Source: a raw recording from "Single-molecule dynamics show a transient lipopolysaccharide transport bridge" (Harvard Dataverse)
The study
The authors film bacteria (inferred to be live Escherichia coli) with one dye-labelled subunit of the LPS transport machine, LptA, B, C, D or E. These proteins carry LPS from the inner to the outer membrane. Recordings are made for tracking or, more slowly, for spot lifetimes, some with altered LptC expression or LpxC inhibition.

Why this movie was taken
It is one of several lifetime recordings of untreated cells, with labelled LptA or LptC. Grey is LptA, the periplasmic subunit; tag and exact dye are unknown. There is a single panel, with no stimulus recorded and no cell outlines. TIRF lights only the cell side next to the coverslip. These are the first 150 of 400 frames, 0.50 s apart (0 to 74.8 s of 200 s; exposure unknown). A spot-rich 30.7 µm square was cropped and enlarged to 0.080 µm per pixel, smoothed, with a static background subtracted and fixed contrast; the brightest objects saturate. No bleach or drift correction. Spots are diffraction-limited and can vanish by bleaching, blinking or leaving the lit zone; some may be dye on the glass. Brightness and counts cannot be compared between movies.

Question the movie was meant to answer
How long do individual LptA spots stay visible in untreated cells, and how do they behave meanwhile?

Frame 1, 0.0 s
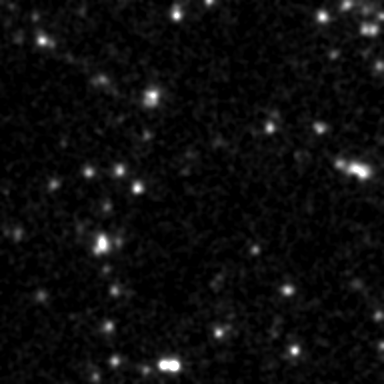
LptA is the periplasmic link in the machine that supplies LPS to the outer leaflet of the *E. coli* outer membrane. In other work, the ATPase LptB drives LptF and LptG to extract LPS from the inner membrane and pass it to LptC. LPS then slides along the joined β-jellyroll grooves of LptC, LptA and the LptA-like domain of LptD, and LptD with LptE inserts it into the outer membrane. LptA has no membrane anchor, so a free copy should diffuse through the periplasm and blur, whereas a copy docked in a bridge should be held nearly still between the two membranes. Spot lifetime therefore probes how long a bridge holds its LptA, although bleaching can cut it short.

At the start, labelled LptA is concentrated at several dozen separate sites, mostly compact spots of differing brightness, as expected if many copies are already held in place. A few sites are saturated and elongated or doubled, so several LptA molecules probably lie close together there, perhaps in neighbouring bridges. Fainter, hazier patches could be moving LptA or molecules at the edge of the lit zone. One frame cannot separate bound LptA from dye stuck to glass, nor assign spots to cells.

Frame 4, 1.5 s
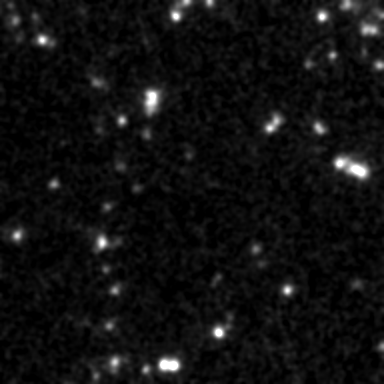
Labelled LptA is turning over at some sites within a second or so while it stays put at others, as expected if bridges hold their LptA for different lengths of time. Of three neighbouring bright spots, one dims sharply by 1.0 s and leaves a faint remnant, the second dims and is gone by 1.5 s, and the third falls to a faint patch only at 1.5 s. An isolated spot elsewhere is lost entirely between 1.0 and 1.5 s. None visibly moves away first, so LptA may have left its bridge and diffused too fast to follow, but bleaching or blinking would look the same.

Gains are more telling, because bleaching cannot make them. A compact spot appears at a previously dark site by 1.0 s, strengthens and stays in place, probably LptA docking, although a dye recovering from a dark state is possible. Many other spots, including the brightest pair, keep their positions, so they are immobilised, in bridges or on glass.

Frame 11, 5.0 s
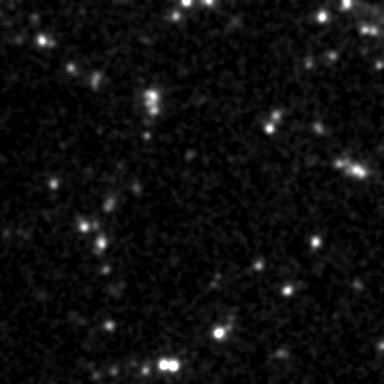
LptA keeps arriving at new sites as well as leaving old ones, so this looks like exchange between mobile and held pools rather than simple bleaching. Four spots that were absent or barely visible at 1.5 s are now clear. One emerges by 2.5 s and stays put; another is faint at 3.0 s, then strengthens beside a long-lived spot. A third goes from dim at 4.5 s to bright at 5.0 s, and a fourth appears at 5.0 s, close to where two faint spots vanished by 2.0 s. Mobile LptA docking into incomplete bridges would explain this, though dye recovery or entry into the lit zone remains possible.

Losses vary: one spot disappears between 3.0 and 4.0 s, while another fades over several frames. One site dims at 2.5 s and partly regains signal at 5.0 s, through blinking or a new LptA. The large elongated cluster changes shape and dims, probably as some of its several copies leave or bleach, whereas the brightest pair hardly changes.

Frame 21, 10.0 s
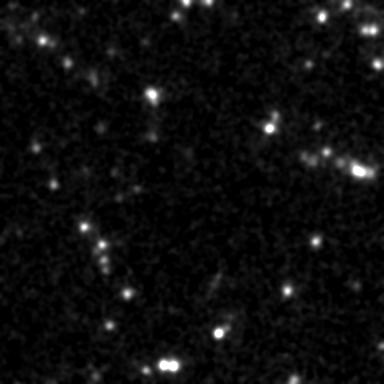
LptA dwell times now separate into roughly second-long visits and stays longer than the interval, consistent with a mobile pool sampling bridges beside firmly held copies. A spot at the left edge is clear at 7.5 and 8.5 s but gone by 9.0 s. Beside the large elongated cluster, one site fades by 6.5 s, flares at 7.5 s and is empty at 8.5 s, when a spot appears over 1 µm away and persists. LptA could have released and redocked there, but a different copy is equally plausible.

Another spot shifts about 0.5 µm between 7.5 and 8.5 s and then stays, suggesting a short hop or replacement. One faint arrival strengthens by 8.5 s and holds. A faint streak about 2 µm long may be mobile LptA blurred along one cell's periplasm.

The stacked group loses its lower signal while its upper site brightens, so departures and arrivals probably overlap. The brightest pair and several single spots stay fixed, either bridge-held or on glass.

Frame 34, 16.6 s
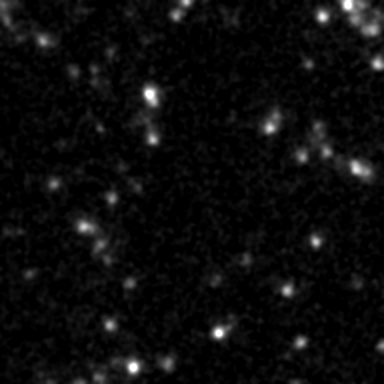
LptA held long at one site can still be lost abruptly. The brightest pair, fixed until now, loses most of one member at 11.0 s; the other stays bright through 16.1 s and is gone by 16.6 s, leaving only haze nearby. Separate, sudden losses suit single copies or tight groups releasing or bleaching independently. A bright spot appears about 3 µm away at 16.1 s, while the survivor is still fully bright, so a different copy probably docked there rather than the lost one relocating.

Arrivals continue and differ in outcome. LptA below the central bright site is bright by 10.5 s and holds through 16.6 s. At lower right, one spot shows only at 11.0 s, nothing is seen there at 11.5 s, and a spot about 0.7 µm away appears at 12.0 s and stays: a failed docking and then a lasting one, by the same copy or another. Two spots to the lower left of the central site also show at 11.0 s and are gone at 12.0 s, as brief or failed docking would produce. Slight defocus may explain some broadened spots at 16.6 s.

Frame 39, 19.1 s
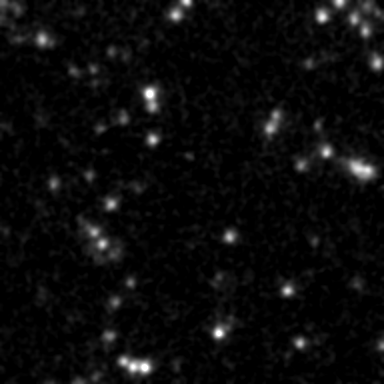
LptA is moving between separate sites within short stretches about the length of one cell, as expected if unanchored copies diffuse through the periplasm between brief dockings. Above the left-hand chain, a spot is lost, LptA shows about 1.2 µm away through 17.6 s, and from 18.1 s a spot holds about 1.8 µm back the other way. One copy could be hopping, or different copies could be alternating. The chain itself also rearranges: its upper spot, held for about 14 s, is lost by 18.1 s, and a dimmer one is in place about 0.9 µm along from 18.6 s, by relocation or replacement.

Elsewhere LptA settles: a central spot, faint at 17.1 s, is bright by 17.6 s and fixed through 19.1 s. At the bottom, the spot that arrived at 16.1 s gains one neighbour by 17.6 s and another by 18.6 s, each about 0.9 µm away, perhaps bridges filling in turn in one cell. By contrast, a steady spot right of centre is nearly lost within the last half second, by release, bleaching or blinking.

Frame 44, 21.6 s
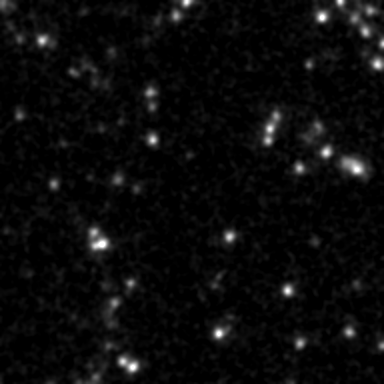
LptA is being exchanged at some sites while neighbouring sites keep theirs. In the stacked pair above centre, the saturated upper spot drops to about its partner's level between 20.1 and 20.6 s and both are faint by 21.6 s. This stepwise loss suggests that several copies were released or bleached separately. The bottom row of three holds until 20.6 s, then loses its end member by 21.6 s, leaving the other two.

LptA also arrives: a lower-right spot appears at 20.6 s and stays, and the right-hand pair gains a third spot about 1 µm along at 21.6 s, probably another bridge filling. The hazy left chain tightens into compact spots, as if mobile copies became held.

Above that chain, the spot from 18.1 s and one about 2 µm away coexist at 20.1 s; the first is then lost and the second flickers. Two copies therefore probably coexist there, which weakens the single-hopper reading.

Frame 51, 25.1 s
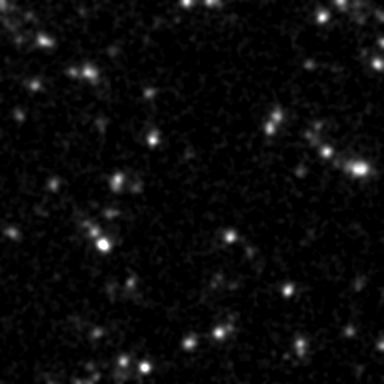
LptA keeps redistributing along closely spaced sites, as expected if one periplasm holds several bridges that fill and empty independently. The large elongated cluster on the right thins into a string of separate spots by 23.1 s and is reduced to two by 24.1 s. It then brightens sharply between 24.6 and 25.1 s, so it gains LptA (or recovered dyes) as well as losing it. In the left-hand cluster, one member is lost by 22.6 s while its neighbour persists and reaches saturation at 25.1 s, perhaps because another copy docks within the same unresolved spot.

Just above that cluster, a spot emerges at 22.1 s, holds through 23.1 s and is gone at 24.1 s: a brief visit. The bottom pair loses one member by 24.1 s, and a bright spot appears about 1 µm away at 25.1 s, by redocking or a different copy. Hazy LptA at upper left becomes compact and brighter by 24.6–25.1 s, probably as mobile copies are captured. Several isolated spots remain fixed throughout.

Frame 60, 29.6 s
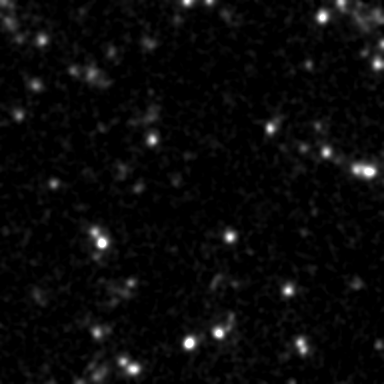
LptA-rich sites can fill over seconds and empty within one, as expected if a few copies gather in neighbouring bridges. Left of centre, an elongated site sharpens, stretches again and saturates by 28.1 s, but at 29.1 s only faint patches remain nearby. Probably closely spaced copies were released, although bleaching or blinking is possible.

At the left edge, a compact spot smears into a haze at 26.6 s and is lost by 29.1 s. Bleaching alone would not spread it, so this looks more like LptA coming loose and diffusing, or moving out of focus. In the bottom pair, the bright newcomer of 25.1 s is gone by 26.1 s, and at 29.1 to 29.6 s LptA docks beside the survivor where the pair's other member was lost about 5 s before, as if that bridge had refilled.

The large right-hand cluster splits, dims, becomes a row at 27.1 s and re-concentrates toward its outer end, so LptA probably exchanges among its sites. About 2.5 µm from the long-held bottom-centre spot, LptA newly docked at 25.1 s saturates by 25.6 s and then holds. Several isolated spots stay fixed.

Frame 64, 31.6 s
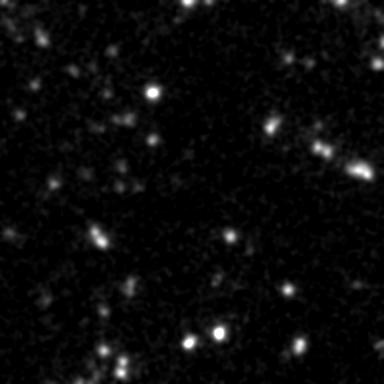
Mobile LptA appears to be captured at a site within about a second. Above a long-lived spot left of centre, the haze at 29.6 s resolves into faint spots by 30.1 s. By 30.6 s LptA forms a line almost 4 µm long, roughly one cell length, with its far end brightest. By 31.1 s the intermediates are gone, and the far end is saturated and stays fixed. Diffusing copies probably docked there, perhaps in neighbouring bridges; independent arrivals or dye recovery are possible. A smaller version may occur at bottom centre, where a faint tail fades as its adjoining spot brightens.

Elsewhere LptA departs: a bright upper-right spot, steady since the start, is nearly lost at 30.6 s, by release or bleaching, whereas the pair in the left-hand chain keeps its LptA. The bottom-left pair again keeps one member while the other vanishes at 30.1 s and a new neighbour holds a different position from 31.1 s. On the right, a faint spot brightens in steps closer to a fixed one, through slow movement or successive docking.

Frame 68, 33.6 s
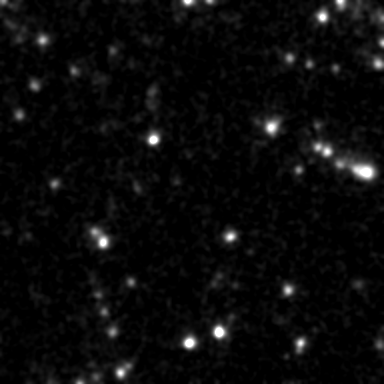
LptA captured about 2 s ago is released again, so that docking was short-lived. The saturated spot at the far end of the earlier line dims at 32.1 and 32.6 s and is gone by 33.1 s, leaving a faint, elongated haze. Meanwhile the long-lived spot almost 4 µm away brightens to saturation by 32.6 s and holds. Copies released in steps may have diffused along one cell's periplasm and redocked there, but independent bleaching and arrival would look similar.

On the right, the large LptA cluster thins into an evenly spaced row by 33.1 s, then brightens sharply at its outer end at 33.6 s, repeating its earlier behaviour. This suggests that several fixed, closely spaced bridges share a mobile pool.

Left of centre, two LptA spots sharpen at 32.6 s and vanish by 33.1 s, probably brief dockings. Near the upper-right edge, the site that lost its LptA at 30.6 s regains it, faintly at 33.1 s and brightly at 33.6 s, as the same bridge refilling would produce, or one dye returning from a dark state of about 2 s.

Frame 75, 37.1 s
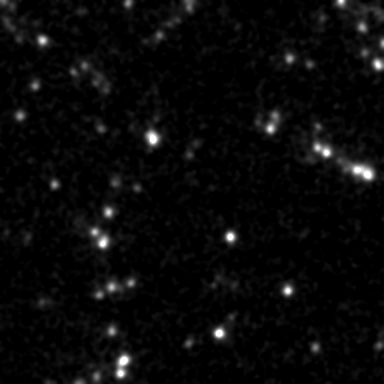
LptA is being captured between sites that already hold it, as expected if mobile copies patrol a periplasm with several fixed bridges. Lower left, two spots nearly 3 µm apart are joined by a faint streak at 36.6 s, and at 37.1 s a compact spot sits between them: probably a diffusing copy docking, though one frame cannot show it will hold. Below them, a spot seen only from 33.6 s is lost by 35.1 s and returns at the same place at 37.1 s, through dye blinking or the bridge refilling.

Other arrivals hold: about 1 µm from the bottom survivor, LptA reappears from 35.6 s within about 0.1 µm of the site emptied at 33.1 s, and is now brighter than before, so a fresh copy probably docked there. Another spot settles above the left-centre pair. That pair gains a third member only at 36.1 s, a brief visit.

Losses continue. Bottom centre, a saturated spot drops sharply by 34.1 s, then to a faint remnant that persists, probably several copies leaving or bleaching in turn, while its neighbour about 2.5 µm away stays fixed.

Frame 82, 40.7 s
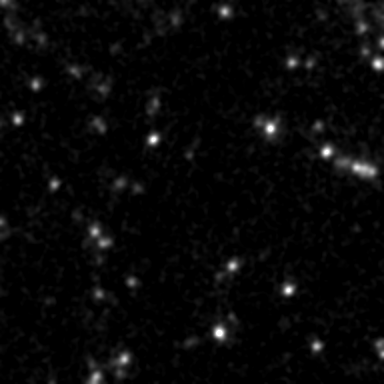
LptA leaves both short and longer dockings here. The compact spot that appeared between two others at 37.1 s is already reduced to a faint line by 37.7 s, so that copy touched down only briefly. The spot that returned just below it also fades by 38.2 s, so if a bridge refilled there, it did not keep its LptA.

A bright spot fixed near the centre since 17.1 s keeps its usual brightness to 39.2 s, drops to about a third at 39.7 s and is gone by 40.2 s. So sharp a loss after about 22 s fits a single release or bleaching event partway through an exposure, and does not need several copies. LptA then appears over 2 µm away at 40.7 s, by redocking or as another copy. By contrast, the upper member of the left-centre trio holds to 39.7 s and is lost within the next half second, while its neighbours remain.

Near the top edge, LptA arrives by 39.2 s, strengthens and holds. The large right-hand cluster dims and re-forms, and its inner pair drops to one site by 39.7 s, continuing its exchange.

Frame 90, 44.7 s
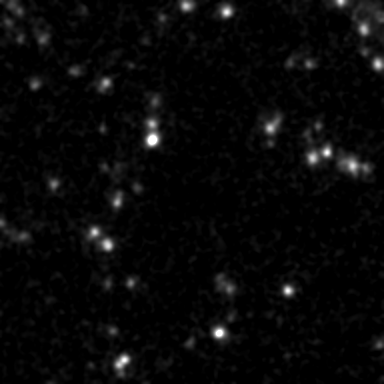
LptA repeatedly lands beside sites that already hold it, as expected if a fixed bridge and its free neighbours draw on one mobile pool. At bottom centre, a steady spot elongates at 42.2 s, saturates broadly through 43.2 s and is compact again by 44.7 s. An extra LptA probably docked within the same unresolved spot and left, while the first stayed.

Next to the right-hand cluster, LptA holds about 2 µm inward of the fixed spot from 42.2 to 43.2 s, is lost by 44.2 s and is bright about 1.3 µm away at 44.7 s: one copy hopping, or two in turn. Near the top edge, haze at 44.2 s becomes a compact spot at 44.7 s, probably by capture.

The copy that arrived near the centre at 40.7 s had gone by 41.2 s; another flares about 0.5 µm away at 44.2 s and disperses. The left-edge spot is lost abruptly by 42.2 s, whereas the lower-right one fades over about 3 s; release and bleaching both fit.

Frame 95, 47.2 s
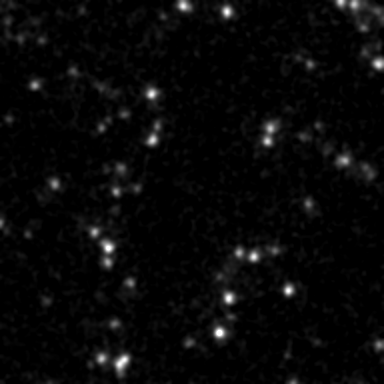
LptA newly populates a previously dark stretch within two seconds, probably as mobile copies land at several sites in one cell. Above the bottom-centre haze, a faint patch at 45.2 s becomes one spot, then two by 46.2 s. One blurs at 46.7 s, and three are lined up over almost 3 µm at 47.2 s. Entry into the lit zone is an alternative. The haze itself narrows to a compact spot that brightens by 47.2 s, as expected for capture.

Beside the right-hand cluster, the inner LptA spot is lost by 45.7 s and the long-fixed one, held for about 37 s, abruptly by 46.2 s, just as the hazy cluster sharpens: relocation, or bleaching plus independent capture.

Left of centre, the long-lived spot dims in the last half second while LptA brightens almost 4 µm away, apparently reversing the earlier transfer. However, a dimmer spot that had sat about 0.6 µm from that far site since 45.2 s vanishes in the same frame, so a short local hop could supply the signal instead. At bottom left, a neighbour arrives by 46.2 s and holds.

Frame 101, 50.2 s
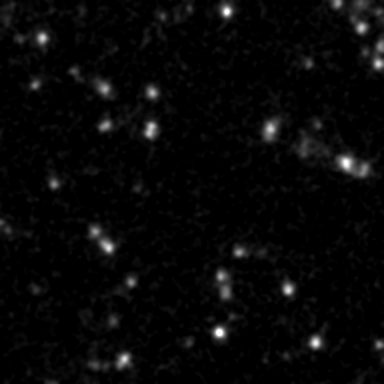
LptA lands at several neighbouring sites but stays at few of them, so most dockings here look brief. In the line of three from 47.2 s, the brightest middle copy is lost by 47.7 s and one end by 48.2 s; only the other end still holds. The bottom-left neighbour called held is also gone by 48.7 s, so it stayed only about 2 s.

Left of centre, LptA stays bright at the far site while the long-lived site almost 4 µm away, filled for over 36 s, falls faint by 47.7 s and then stays empty. From 49.2 s LptA is instead held about 0.7 µm short of it, and the far site dims at 50.2 s. LptA is therefore redistributing along one stretch, probably between separate bridges, though independent arrivals remain possible. Below the former line, LptA appears at 48.7 s as the spot about 1.5 µm away fades; signal returns near there by 50.2 s, suggesting hopping plus another copy.

The right-hand cluster concentrates, splits and re-brightens, with mobile-looking haze beside it. At upper left, haze condenses into a compact spot, and at lower right a faint site turns bright within the last half second, probably by capture.

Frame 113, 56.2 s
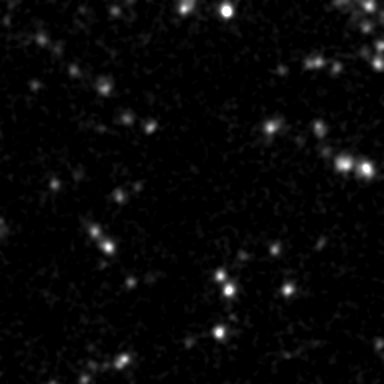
LptA is refilling sites it left earlier, which bleaching alone cannot do, so such sites probably contain bridges that stay put while their LptA changes. The right-hand cluster's outer end is only haze at 51.2 s, turns saturated by 52.2 s within about 0.2 µm of where LptA was held until about 38 s, and stays bright through 56.2 s. At bottom centre, the lower of two neighbours is lost by 51.7 s and returns faintly in place at 54.7 s, but the spot that saturates at 55.7 to 56.2 s lies about 0.4 µm away, so a neighbouring bridge probably filled.

Capture again follows mobile signal: near the top edge, haze becomes a short streak by 52.2 s, then a compact spot that holds from 53.2 s. In the former line of three, the last held end is lost by 55.2 s as the faint LptA about 3 µm along sharpens. LptA also fills a row over 4 µm long at upper right by 56.2 s.

The lower-right copy captured at 50.2 s lasts under 4 s, dimming before it is gone by 54.2 s. The left-centre pair and several single spots stay fixed.

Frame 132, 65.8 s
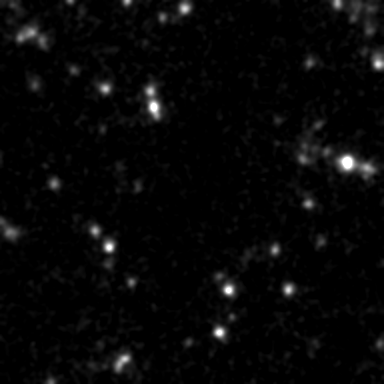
LptA keeps redistributing along one stretch left of centre, where docking, release and redocking within a single periplasm is the likeliest reading. Its lower spot weakens by 57.7 s, and by 59.2 s LptA sits almost 3 µm away. That site fades, then flares at 62.8 s with fainter copies between the two positions. LptA is a streak at 64.3 s, as mobile copies would leave, and at 65.8 s it is concentrated in a saturated spot beside a dimmer one. Bleaching cannot produce that recovery.

Long-held LptA is lost too. On the right, a bright spot present since the start drops by more than half at 58.7 s and is gone by 59.2 s, and a saturated top-edge spot goes between 59.2 and 61.2 s, by release or bleaching. Upper right of centre, LptA arrives by 59.2 s, stays fixed through 64.3 s and is gone at 65.8 s: an intermediate visit of at least 5 s. At bottom centre the upper neighbour is lost at 64.8 s, while the lower, newer site has held about 10 s. The right-hand cluster's outer member dims, recovers and dims again, while the inner ends saturated, continuing its exchange.

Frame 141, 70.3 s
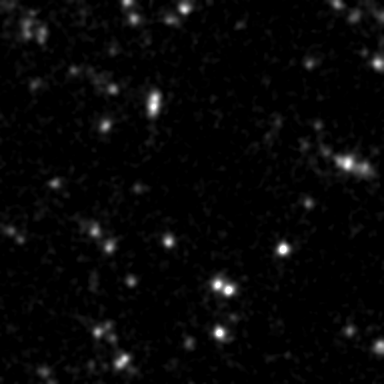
LptA is being captured beside a site that already holds it, while another long-held copy is lost. At bottom centre, a saturated spot appears at 67.3 s between the lower site, which has now held roughly 14 s, and the position of the upper neighbour lost at 64.8 s. It starts out drawn out, then becomes compact and stays saturated, about 1 µm from the lower site and about 0.7 µm from the old one. Mobile LptA probably settled into another bridge in the same cell, rather than refilling the emptied one.

To their right, a spot steady since the start falls to about a third by 68.8 s, pauses there, and is gone by 69.8 s, as two labels lost in turn would look. At 70.3 s LptA saturates over 3 µm away. That new signal lies about 0.6 µm from a dimmer fixed spot that has disappeared, so a short hop or an unrelated arrival is likelier than redocking from so far.

Left of centre, the redistributing stretch drops to a faint streak at 67.3 s, then regains a saturated spot by 68.8 s, which fits exchange better than bleaching. LptA also reaches a dark site near the centre by 67.3 s and holds for at least 3 s.

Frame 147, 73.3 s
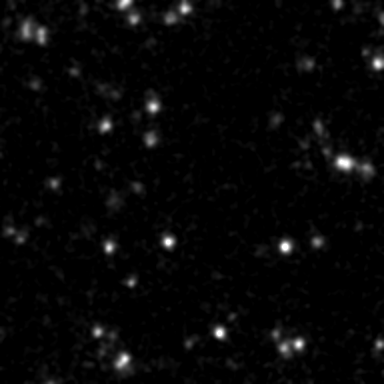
LptA held for quite different times at two adjacent sites is lost from both in quick succession. At bottom centre, the lower site, filled since 55.7 s, dims at 71.8 s and leaves only a trace at 72.3 s after about 16 s. The upper copy, captured at 67.3 s, stays bright to 72.3 s, then fades and is gone by 73.3 s, after about 5 s. Release or bleaching fits either. Near the top edge, LptA visits for only about 1 s, at 71.3 to 71.8 s.

To the lower right, several faint LptA spots scattered over almost 6 µm give way to three close together by 72.8 s, one then brightening: probably captures at nearby bridges. The lost pair lies about 7 µm away, probably too far to share a cell.

Left of centre, the elongated site loses its upper part as LptA appears 2.6 µm away at 72.8 s and strengthens, again fitting exchange along one periplasm. The left-centre pair loses its upper member by 73.3 s, after about 54 s of nearly constant brightness, so some LptA is held far longer than at bottom centre.

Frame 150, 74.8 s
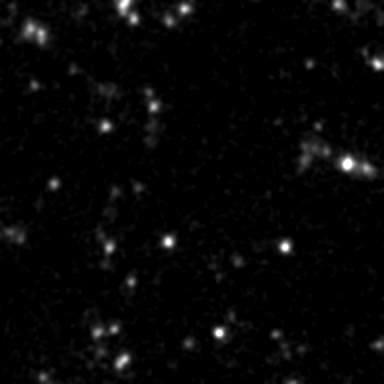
LptA captured only a second or two ago is already being lost again, so most of these latest dockings were short. Of the three lower-right copies, one nearly vanishes by 73.8 s and the brightest holds to 74.3 s, shifts slightly, then leaves a trace; only the faint third remains. Release or bleaching fits.

Left of centre, LptA that had appeared 2.6 µm from the elongated site fades by 73.8 s into a faint trail leading back, while a compact spot re-forms at that site's upper end by 74.3 s. This again suits exchange within one periplasm, though it need not be the same copy. Near the upper right, haze beside a dim, fixed spot clears by 74.3 s and leaves that spot unchanged, so mobile LptA probably passed it without docking, or left the lit zone. Beside the right-hand cluster, a compact spot at 74.3 s spreads into a hooked haze, as mobile copies would, while the cluster's saturated member stays.

Several bright spots have not moved, so firmly held LptA, or dye on glass, still coexists with a rapidly exchanging pool.

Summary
LptA is the periplasmic link of the LPS bridge. In other work, LptB2FG extracts LPS from the inner membrane and passes it through LptC, LptA and LptD–LptE to the cell surface; LptA is soluble (PMC8727689) and binds LptC only moderately, with an estimated Kd near 4 µM (PMC5575297). Free copies should therefore diffuse and blur, while docked copies should hold still.

In this movie, compact LptA spots coexist with changing haze throughout. Losses and gains begin by 1.0–1.5 s, and dozens of sites are still occupied at 74.8 s, although the summed signal falls by about half, probably mainly through bleaching. Haze or streaks repeatedly become compact spots, probably capture (30.6–31.1, 44.2–44.7, 51.2–53.2 s), and spots sometimes spread back into haze (26.6, 74.8 s). Some sites empty and refill in place, including an upper-right one (30.6–33.6 s) and the right-hand cluster's outer end (38–52 s). Other spots barely move. A mobile pool exchanging with fixed bridges fits best, although bleaching, blinking, focus and dye on glass all contribute.

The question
Partly answered. Visible lifetimes are broad and mostly short: of about 375 bright visits with both ends in view, half last 1.5 s or less, a fifth last at least 5 s, and about one in twenty lasts at least 20 s. Crowded sites break some visits up, so these are rough values. Long examples are about 22 s near the centre (17.1–40.2 s), 37 s beside the right-hand cluster (8.5–46.2 s) and 54 s in the left-centre pair (18.6–72.8 s). About five sites, such as the bright bottom-centre spot, are occupied from 0.0 to 74.8 s, so their true lifetimes are cut off at both ends. Meanwhile most spots stay in place; others shift, flicker, brighten in steps or alternate with neighbours. One dim isolated spot stays evenly lit in every frame, so the dye can probably last far longer than a typical visit, which favours release for many brief ones. The movie still cannot give bridge dwell times, because release is not separated from bleaching or blinking, one copy may replace another unseen, and permanent spots may be on glass.

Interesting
1. LptA returns to the same sites. Of 186 new bright spots, 41 appear within 0.13 µm of a site vacated more than 1 s earlier, against about 6 expected if they landed at random nearby; 23 do so after more than 10 s (about 4 expected). In the bottom row, two sites refill in place (21.1–25.1 and 23.6–29.6 s). Bridge parts may outlast their LptA. Confidence is moderate, since long dark states could mimic it. Test: two-colour imaging with LptD or LptC, plus fixed cells to measure blinking.

2. Sites almost 4 µm apart left of centre trade brightness (31.1–33.1 s). A reverse exchange at 47.2 s is less clear, because a short hop could explain it. Across the movie, a loss is followed within 1 s by a gain in the same lit area 41 times, against about 24 (17–31) when times are shifted. Sites may share one small LptA pool within a cell. Confidence is low to moderate, because cells are not outlined. Test: cross-correlate sites within and between outlined cells, or track LptA at millisecond exposure.

3. Some spots lose brightness in stages (20.1–21.6, 33.6–34.6, 67.8–69.8 s). Several LptA copies may share a bridge or lie in adjoining bridges; LptA self-associates in solution, although a monomeric mutant still supports growth (PMC5575297). Confidence is low to moderate, since saturation, focus and dye on glass also matter. Test: count unsaturated bleaching steps in fixed cells, and repeat with sparser labelling or the monomeric mutant.

